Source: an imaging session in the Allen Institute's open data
# Somatostatin cells in visual cortex weaken when the mouse stops and rebound as its eyes move

This mouse had a habit. About every five seconds it sprinted, braked, usually tried the water spout and set off again, 639 times in an hour. The habit exposed something that a comparison of running with rest would largely hide. Somatostatin (Sst) inhibitory neurons in two visual areas gave about a third less than their average visual response as the mouse stopped. About a second later they rebounded, typically after a sideways swing of the eye. The same picture drove them twice as strongly at the start of a run as at its end. Through all this, each cell kept its own picture preferences.

The session holds two other surprises. A film shown afterwards drove most cells far harder than the task pictures had. And a handful of cells ignored or opposed what their neighbours did.

## The circuit and the experiment

From other work, Sst cells in the upper cortical layers pool excitation from many pyramidal neurons and return inhibition, mainly to dendrites. They inhibit, and are inhibited by, a second class of interneuron, the VIP cells. The two classes have complementary tastes, with VIP cells favouring weak stimuli and Sst cells strong ones (Millman et al., 2020, eLife). Running increases Sst responses to visual stimuli, especially large ones, but does little for them in darkness (Pakan et al., 2016, eLife; Dipoppa et al., 2018, Neuron). How strongly Sst cells answer a picture therefore helps set how much feedback inhibition that picture recruits.

Here, two-photon calcium imaging followed 48 Sst-labelled cells about 11 times a second in one adult male mouse, head-fixed on a running wheel. Half were in primary visual cortex (V1) and half in the neighbouring lateromedial area (LM), at depths of about 150 and 225 micrometres. One of eight natural pictures flashed for a quarter of a second every three quarters of a second. The mouse earned water by licking when the picture changed, and occasionally a flash was omitted. These were not its training pictures, but it had seen them in five earlier sessions, so they were no longer new. Grey screen and ten repeats of a 30-second film followed the task.

The mouse performed poorly. It caught 59 of 162 changes (36%), licked on 6 of 22 sham changes (27%), and cut short 530 of 719 trials by licking early. It was not blind to changes: it licked within 1.1 seconds of 57% of them, against 30% of comparable repeats. But it almost never licked at speed, and 31 of its misses were licks that came less than a quarter of a second too late.

Forty-three cells, 21 in V1 and 22 in LM, were clearly driven by the pictures. Their signals reached half height about 0.14 seconds after flash onset and peaked at 0.28 seconds. Three other cells barely responded and two were suppressed. Below, a "response" of 1 means the average response of the 43 cells to that same picture. Percent fluorescence is relative to a cell's resting brightness.

## 1. The response follows stopping and starting more than speed

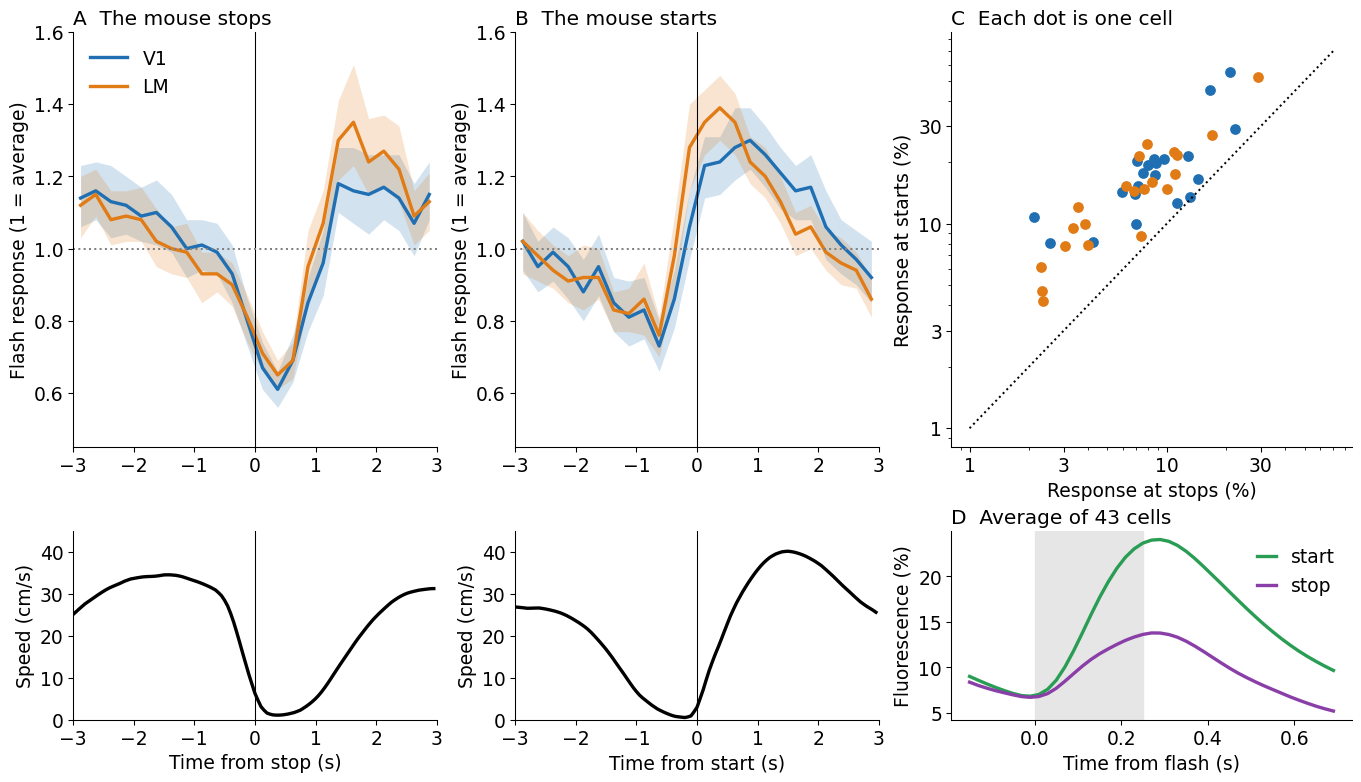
*Responses to flashes falling at different times around stops (A) and starts (B), with 95% intervals and wheel speed beneath. In C, one cell with no response at stops is off the scale. In D, grey marks the flash.*

In the 0.6 seconds or so after the wheel stopped, the Sst response was 0.65 (95% interval 0.61 to 0.68). Over a similar period at the start of a run it was 1.32 (1.27 to 1.37). All 43 cells changed in the same direction, 41 of them by more than chance. V1 went from 0.64 to 1.26 and LM from 0.66 to 1.40. The difference held for each of the eight pictures and in each quarter of the hour. It also needed a picture: when the flash was omitted, stops gave 0.02 and starts 0.07.

Speed was a poor guide. At about 20 centimetres per second, the response was 1.27 if the mouse was accelerating and 0.89 if it was braking. It also faded during fast running, from 1.23 about a second into a run to 0.94 after four seconds. Current speed predicted 5% of the flash-to-flash variance of the population response in held-out data. The course of speed over the surrounding four seconds predicted 22%.

Stopping involves more than the legs, since the mouse licks and the brain shifts slightly. Licking was not needed, as stops without it gave 0.64. Brain movement is harder to set aside, because it accompanies most stops. With the sideways position of the brain matched, stops still gave 0.66 and starts 1.20, but crediting brain movement with everything it could explain left stops at 0.89. Loss of focus is an unlikely cause. Fluorescence just before the flash was almost identical at stops and starts, and the surrounding mesh of Sst fibres dipped about as much as the cell bodies.

A plausible cause is a quickly changing state signal. In other mice, noradrenergic and cholinergic axons in cortex both become active before walking begins, and the noradrenergic signal then decays while walking continues (Reimer et al., 2016, Nature Communications). That resembles the fading seen here, but does not by itself explain the dip. A burst of VIP inhibition or a lull in pyramidal drive during braking could produce it. None of these inputs was recorded.

## 2. The rebound goes with eye movements, while the dip does not need them

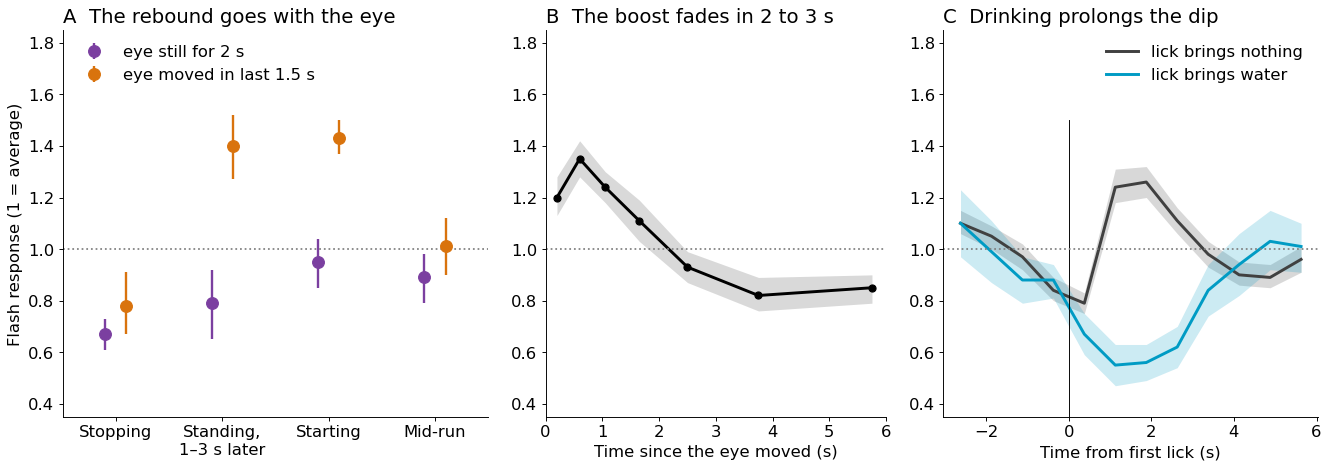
*A: responses in four phases of the routine, with and without a recent eye movement. B: responses after an eye movement, leaving out stops. Both cover the first half hour, when the eye could be tracked well. C: responses around rewarded and unrewarded licks over the whole hour. Bars and bands are 95% intervals.*

The routine included the eye. It often swung sideways about a second after a stop, and it moved around roughly seven in ten starts. The Sst response peaked at about 1.35 some half a second after an eye movement and settled near 0.85 within three seconds. Of the 43 cells, 42 responded more after the eye had moved. Gaze, pupil size and time since the last eye movement together predicted 26% of the response variance, at least as much as the course of running.

Most of the overshoot at starts went with these movements. Starts gave 1.43 if the eye had just moved and 0.95 if it had been still for two seconds, barely above the 0.89 of mid-run flashes with a still eye. A still eye also roughly halved both the gap between accelerating and braking and the fading during a run.

The rebound did not need running. One to three seconds after an unrewarded stop, with the mouse still standing, the response reached 1.40 if the eye had just moved, as it usually had. If the eye had stayed still, the response was only 0.79 (0.65 to 0.92). Standing alone thus brought little recovery. The dip itself remained with a still eye, at 0.67, about a quarter below the mid-run level.

There are thus probably two processes: a modest loss of response on stopping, and a larger boost that accompanies eye movements during pauses and starts. A shift of gaze may place the picture on less adapted retina, or may simply mark a moment of strong arousal. Eye movements in mid-run added little (1.01 against 0.89), so moving the eye is not enough by itself.

## 3. Sst cells weaken before a lick and stay weak during drinking

Because the mouse braked in order to lick, the cells gave some warning. Flashes that were shortly followed by a lick drew a response of 0.88, against 1.05 for other flashes. The pattern across cells predicted a coming lick with a score of 0.75, where 0.5 is chance and 1 is perfect. The wheel alone scored 0.93, however, and adding the cells did not improve it. The cells reflected an action already under way and showed no separate sign of a decision.

What happened next depended on the outcome. Between 0.8 and 2.5 seconds after a fruitless lick, the response rebounded to 1.24. After a lick that brought water it stayed at 0.55, and it took about four seconds to recover. This held when only flashes with the wheel still were compared (1.23 against 0.54). Part of the gap went with the eye, which usually moved after a fruitless lick and seldom during drinking; with the eye still, the figures were 0.94 and 0.54. Continued licking at a dry spout left the response near normal, at 1.04.

During drinking, then, the pictures recruited about half the usual Sst activity. One guess is that this frees pyramidal dendrites from inhibition just when a reward could strengthen their synapses. A plainer possibility is that the whole visual cortex responds less while the animal drinks. Rewards also always followed a picture change, and the brain stayed displaced during drinking, so reward, swallowing, posture and stimulus history are entangled.

## 4. The cells fluctuate together but keep their own preferences

Sst cells varied together from one flash of a picture to the next. The average correlation between two cells was 0.21 within V1, 0.21 within LM and 0.14 across the areas, against zero when the records were shifted in time. The summed responses of the two areas correlated at 0.61. One common fluctuation carried 22% of the variability, and the next largest carried under 7%. The main structure was one broad group spanning both areas, within which cells of similar taste were more tightly linked.

Running, licking and brain motion explained only part of this. Removing them left correlations of 0.17 within areas and 0.10 between them, and eye movements accounted for a little more. Common pyramidal input or an unmeasured state signal probably supplies the rest.

The common fluctuation scaled responses without much reordering them. From stops to starts, the response to a cell's best picture grew 2.1-fold and that to its worst 2.2-fold. The typical cell answered three or four of the eight pictures at more than half its best strength, and its profile across pictures correlated at 0.95 between the two half hours. The single favourite stayed the same in 27 of 43 cells, close to the 30 expected from random splits of the session.

These graded preferences were enough to identify the picture on 97% of held-out flashes, and on 94% even during stops. A readout learned in the first quarter hour was still 93% correct in the last. The pattern of Sst activity is thus specific to the picture, perhaps because each cell samples a different set of pyramidal neurons or a different part of the scene.

## 5. A film lifts peak fluorescence fourfold, with one shared lull

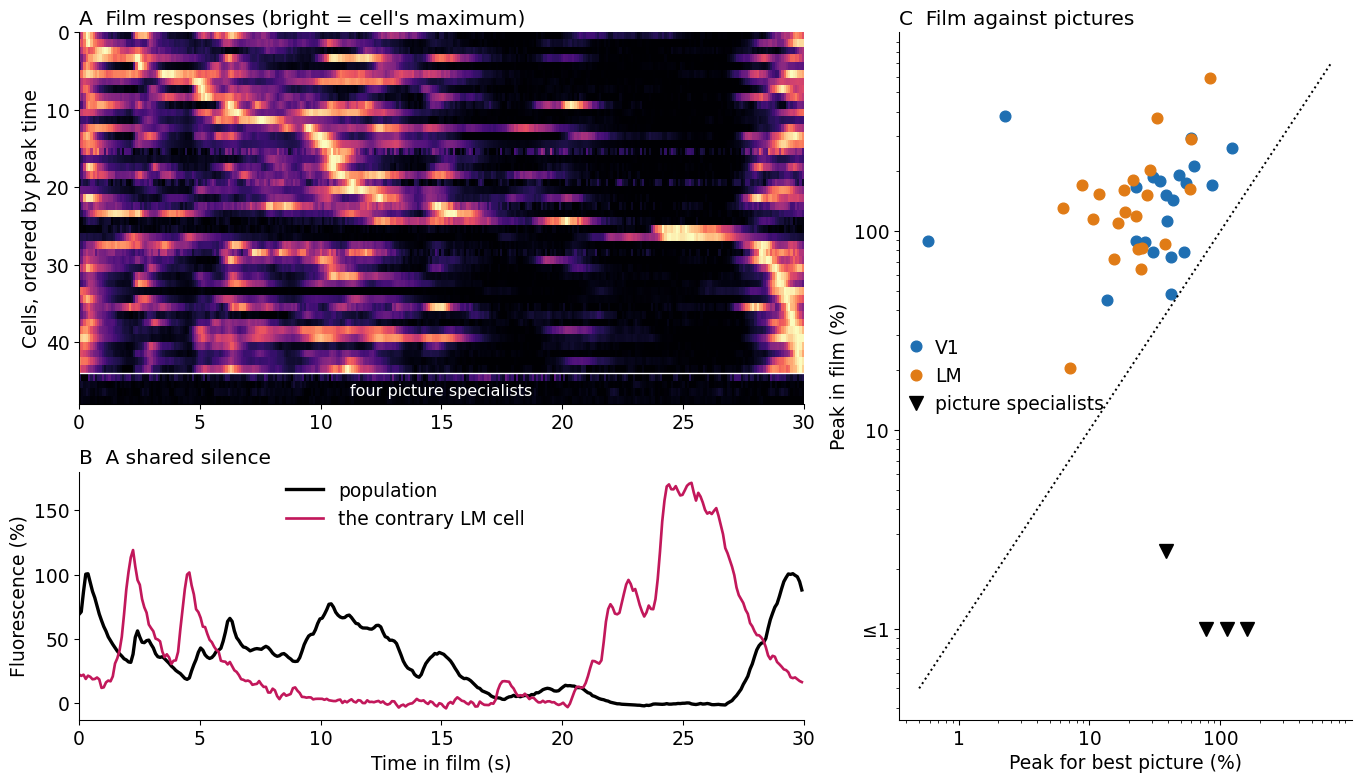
*A: each cell's average over ten showings. B: the population average and one exceptional cell. C: peak responses to the film and to each cell's best picture; the dotted line marks equality.*

The average picture response used only a small part of the cells' range. Among the 46 cells not suppressed by pictures, 42 reached a higher peak in the film than for their best picture. The median ratio was four, with each film peak located on one set of showings and measured on the others. Mean fluorescence stood 32% above the grey-screen level in the film and 8% above it in the task. One V1 cell that rose by only 2% for its best picture rose by 380% in the film. Judged on the task alone, it would have seemed unresponsive.

The drive was very uneven. From 17 to 27 seconds into the film, population activity fell to about 7% of its level in the rest of the clip, and for the last five of those seconds it was at the grey-screen level. The lull came in all ten showings, although the mouse ran slightly faster then on average. V1 and LM followed nearly the same time course, with a correlation of 0.82.

The calcium signal builds up during sustained firing, so the fourfold figure is not a ratio of spike rates. Over a span as short as a flash, the steepest rise in the film was about twice that for the best picture. Excitatory synapses onto Sst cells are known to strengthen during sustained firing, so continuous, moving input may suit them better than brief flashes. But the film also offered many more scenes and came last, outside the task. The lull shows that content matters, although the film's frames were not available to reveal which feature.

## 6. Four cells are picture specialists that ignore the film

The four exceptions, two in each area, all lay at the shallower depth, which held only a third of the cells. Each responded to one picture about twice as strongly as to any other, or more, and one responded to a single picture only. Their picture peaks were large, from 39% to 158%, yet their film peaks were a few percent at most. Six other cells were about as selective but answered the film, so it is the silence that sets these four apart. They had not faded from view, since all four still responded well in the last quarter hour of the task.

They also followed the common fluctuation only weakly. Even during their favourite pictures, their correlation with the population ranged from −0.04 to 0.25, against a median of 0.52 for the other cells. Their timing differed among themselves. One LM specialist reached half height within about 0.06 seconds, while the other responded only after the picture had gone.

These cells may be driven by a few sharply tuned inputs instead of a broad pool. They may also be a different cell type. This mouse line labels some fast-spiking interneurons, although only about 2 to 3% of labelled cells in the upper layers of V1 (Hu et al., 2013, Frontiers in Neural Circuits). The four were picked out after the fact, so they suggest a class without establishing one.

## 7. A new picture pushes different cells in opposite directions

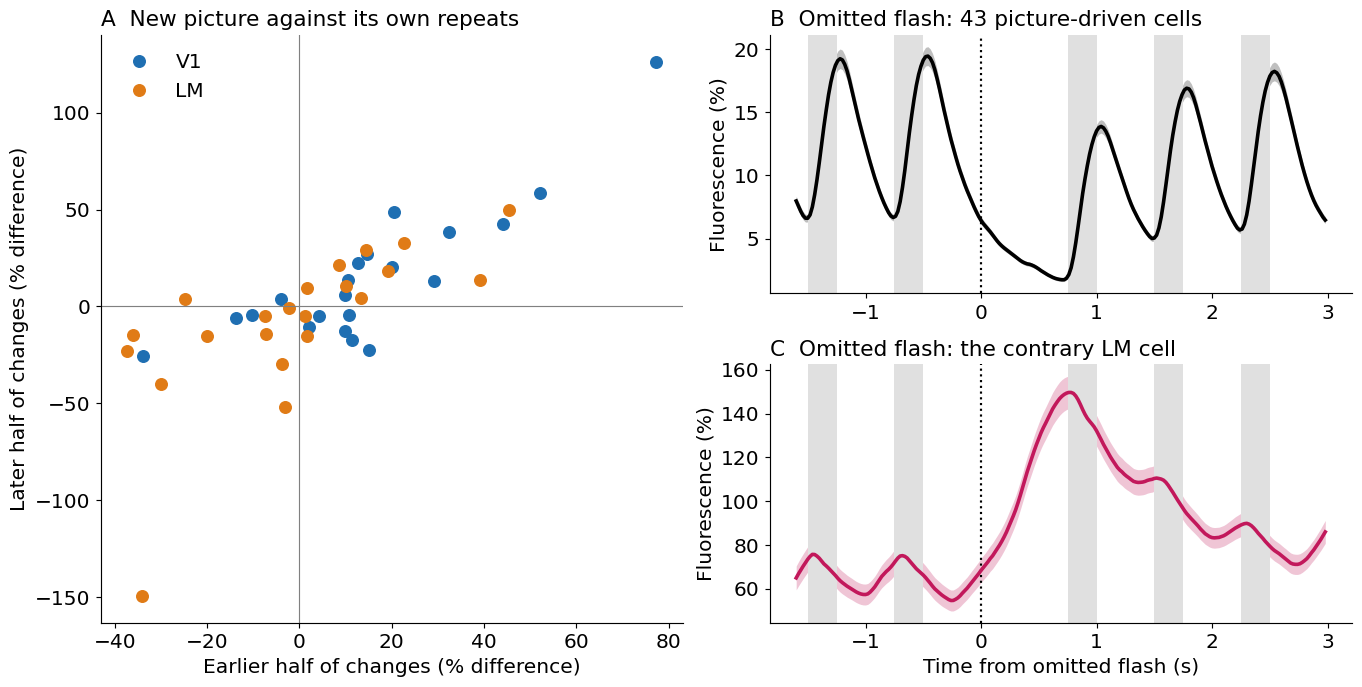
*A: how much more or less each cell responded to a new picture than to its later repeats, in two halves of the session. B and C: activity around an omitted flash. Grey bars mark pictures.*

Average Sst fluorescence marked a change only weakly. After allowing for running and licking, the first flash of a new picture drew 9% more response than its later repeats. That average concealed a split. About twelve cells responded more to the first flash, by a median of 31%, and lost most of the excess within two repeats. About five responded less, by a median of 30%. Each cell's tendency was consistent between halves of the session (rank correlation 0.79) and was also evident on changes that drew no lick.

The pattern across cells therefore distinguished a change from the preceding repeat well. It did so equally when the mouse caught the change (score 0.94) and when it missed (0.93), and it did not predict which would happen (0.53). The wheel did better, at 0.74, because the mouse tended to be slowing already on the changes it caught. The change thus reached these cells even on misses, although nothing here shows that the mouse used their signal.

Sst cells that weaken and others that strengthen during prolonged stimulation have been described before (Heintz et al., 2022, Nature Communications). The split here could reflect each cell's balance between adapting pyramidal input and synapses that strengthen with use.

## 8. An omission leaves the population quiet and releases one contrary cell

When a flash was omitted, activity fell in 38 of the 43 picture-driven cells, and the population simply sank to about its grey-screen level. The pause did not refresh the cells, although recovery from fatigue would predict that it should. The next flash drew a response of 0.81, compared with 1.01 before the gap, and was reduced in 41 of 43 cells. These figures allow for the fading fluorescence on which an ordinary flash rides; the raw rise was about the same in both cases.

One LM cell did the opposite of the population in nearly every setting. It was more active on the grey screen than during the task, and each picture pushed it down. On 79% of omissions it climbed, by 70% of its resting brightness on average, until the next picture cut it off. In the film it peaked in the middle of the population's silence. One V1 cell that barely answered pictures also peaked in that silence. Another V1 cell was suppressed by flashes but had little omission response.

The contrary LM cell behaves much as VIP cells do with familiar pictures in this task, ramping up between flashes and through omissions (Garrett et al., 2020, eLife). Its activity on a plain grey screen suggests release from inhibition, with no need to invoke expectation. If VIP cells were ramping in the same way here, their inhibition could explain the weak Sst response after the gap. Nonlinearity of the indicator could also contribute.

## What this adds up to

In this mouse, the Sst population combined a steady pattern, set by the picture, with a shared strength that changed from second to second with the animal's actions. Its visual response was weakest when the animal stopped and drank, and strongest just after the eye moved during a pause or a start. This is one session from one animal with an unusual routine, and neither pyramidal nor VIP cells were recorded. Whether the dip opens a window of reduced inhibition, or just mirrors a quieter cortex, is the main question it leaves.

